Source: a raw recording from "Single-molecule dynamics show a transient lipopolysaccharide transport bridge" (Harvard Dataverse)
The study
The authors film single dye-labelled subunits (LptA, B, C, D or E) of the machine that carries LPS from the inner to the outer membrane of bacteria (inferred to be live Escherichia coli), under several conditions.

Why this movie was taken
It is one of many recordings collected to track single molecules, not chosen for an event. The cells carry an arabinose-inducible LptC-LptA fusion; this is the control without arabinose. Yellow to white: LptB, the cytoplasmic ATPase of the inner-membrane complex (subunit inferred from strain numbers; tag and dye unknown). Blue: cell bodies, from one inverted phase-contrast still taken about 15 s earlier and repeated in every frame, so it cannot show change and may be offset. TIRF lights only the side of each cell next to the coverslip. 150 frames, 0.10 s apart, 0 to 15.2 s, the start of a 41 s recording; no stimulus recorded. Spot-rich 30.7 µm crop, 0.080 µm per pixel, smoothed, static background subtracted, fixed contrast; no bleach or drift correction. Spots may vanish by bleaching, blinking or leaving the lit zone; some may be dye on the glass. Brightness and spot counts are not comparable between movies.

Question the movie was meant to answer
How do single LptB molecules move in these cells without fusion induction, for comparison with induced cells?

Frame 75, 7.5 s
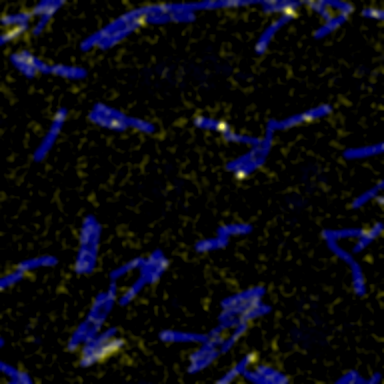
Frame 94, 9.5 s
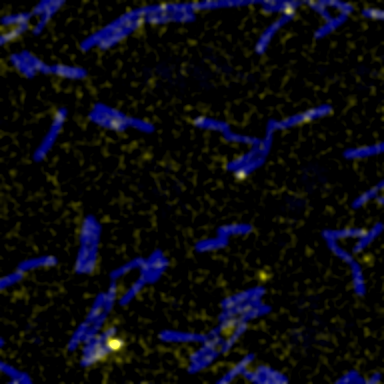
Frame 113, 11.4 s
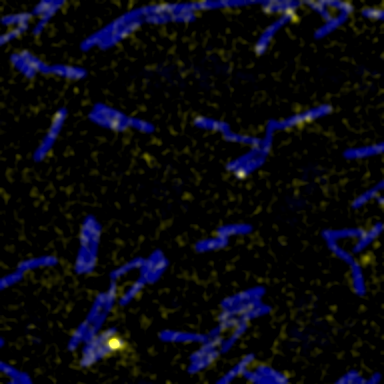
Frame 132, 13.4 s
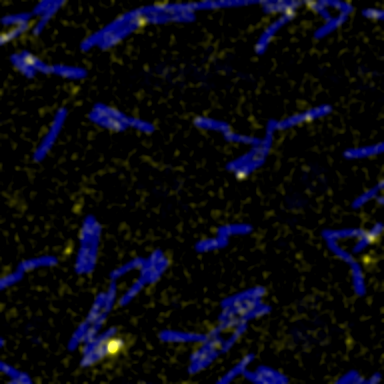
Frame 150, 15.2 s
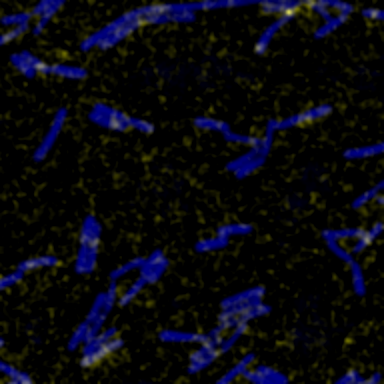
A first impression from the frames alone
A roughly double-brightness LptB assembly is still, then loosens, creeps and splits. Frames: a spot about twice as bright as a held single one stays within about 0.1 µm for over 2.5 s, then shifts by several tenths of a micrometre along the cell from about 12.2 s. The notes record two spots about 1 µm apart at 14.2 s, and both are lost by 14.4 s. Known: LptB works as a dimer. Inference: two labels in one held complex, or two neighbouring complexes, became mobile before they separated, so a held state may have ended in view. A dimer coming apart in a working complex would be unexpected. Two independent molecules crossing inside the diffraction limit is the simpler rival.

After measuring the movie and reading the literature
Bright export-machine spot holds still, loosens, appears split
In one bacterium in one of five movies, a spot two to three times brighter than its neighbours sat still for about three seconds, loosened and showed two peaks just before it was lost, which is more likely two or more labelled particles sharing a small patch than one complex breaking up, although one bright hopping light is not excluded.

What is missing comes first. There is one event in one cell of one movie, no clean repeat in four others, clipped pixels that prevent counting labels, and no two-colour data. The test against a single emitter favoured two emitters only in part.

LptB powers lipopolysaccharide export, and two copies sit in each inner-membrane complex (established knowledge). The first reader saw a roughly double-bright LptB spot stay still, loosen and split. That description is confirmed. The spot is two to three times as bright as held spots, and no other track in the crop is as saturated. For 28 frames it is as still as other held spots. After frame 121 it changes sharply, shifting by 0.3 um on average and 0.65 um by frame 139, while reference spots stay put. At frame 140 there are two peaks about 1.1 um apart, again at 141, and almost nothing at 142. Light above baseline falls from 38k to 21k to 6k, where a held spot is worth 14-22k.

More than one emitter is the better reading, at about 70%. A single freely diffusing emitter gave two successive split frames in none of 400 simulated runs at each speed tried. But a single emitter hopping between two fixed sites did so in 3.5% to 52% of runs at 3 to 30 hops per second, and brief spots elsewhere reached amplitudes near 370.

The start bears on meaning. Peaks at two places in frames 87-93 suggest that two lights came together before the still phase. The light then is erratic, with only about one spot's worth at frame 90, and the cell fluctuates by itself. So a meeting is suggested, not shown; if true, it argues against one complex losing half its LptB dimer, which I put at about 5%. The commonest account would be separate particles sharing a patch by chance or geometry. That place had held one ordinary spot earlier, so a recurring holding site is possible, but neither bridging nor linkage was tested.

Could processing have produced it? Smoothing and upscaling cannot create a two-peaked spot 1.1 um apart, since the fitted spot width is 0.24 um, and the static background cannot make it move. The 0.1 s exposure averages motion and could turn one hopping emitter into two peaks. Clipping limits the brightness ratio. The spot-rich crop and 15 s excerpt favour finding crowded events.

The three automatic candidates in other movies, one uninduced and two induced, were all in crowded cells. The source paper could not be opened; its title says the bridge is transient, so a held state that ends is expected. The nearest paper opened shows confined TonB motion in E. coli. What is left as new is a single possible pairing of LptB spots.

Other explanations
1) One working complex whose two LptB subunits come apart, about 5%. For: LptB is a dimer (established knowledge); two labels possible; light before frame 93 was sometimes already about two spots' worth. Against: two peaks are suggested in frames 88 and 92 before the still phase; three labels are as likely as two. No measurement shows a bond breaking.
2) Two complexes linked, or held at neighbouring outer-membrane sites, about 15%. For: site visited at frames 33-36, shared still phase. Against: no two-colour evidence; separate release times not resolvable.
3) One unusually bright emitter, about 28%. For: near-simultaneous appearance and loss; brief spots elsewhere reached amplitude about 340-370; two-site hopping can give both split frames. Against: two to three times the held brightness for 4.5 s; about one spot's worth of light at frame 90; free diffusion fails.
4) Independent particles sharing a place: the best explanation, about 50%. Other mobile spots exist in the cell, with one near (102,356) until about frame 95.
5) Dye on glass, about 2%: the spot moved along the cell while reference spots stayed still.
6) Drift or repeated frames: excluded. Bleaching and leaving the lit zone cannot be separated.

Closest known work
Nearest paper opened: PMC5147803 (passages), single-molecule tracking of TonB and FepA in live E. coli, with TonB confined to a radius of about 0.27 um. Same: an envelope protein moving in a small region. Different: another protein; no merging or splitting of spots in the passages read. What is left as new is one possible pairing and parting of LptB spots.
PMC10842706 (source, not readable): same data; held and freed subunits by title only.
PMC12498426 (passages): cites the source on bridge lifetime; in vitro NMR and biochemistry, no moving spots.
PMC8629795 (passages): opioid receptor dimers followed by single-molecule imaging with coloured labels; the kind of test needed here; mammalian cells.
PMC5548745 (search result only): receptor dimer dissociation in live cells.
PMC13742822 (opened, short record, no match for single-molecule terms): cryo-EM of the complex.

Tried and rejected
First calibration used wrong coordinates for held spots, redone. Amplitude depends on the model: about 400 with free width, about 560-640 with fixed width. Two-emitter fits in the still phase mostly place the second emitter in cell haze (amplitude about 60-140) and do not resolve a pair. My earlier statement that the bright spot was most likely assembled in view from two particles is withdrawn to 'suggested': light in frames 87-92 is erratic and the cell's own fluctuation before that is large (SD 6.9k). The free-diffusion simulation alone overstated the case; two-site hopping can mimic the split. All 3 candidate repeats were rejected on viewing.

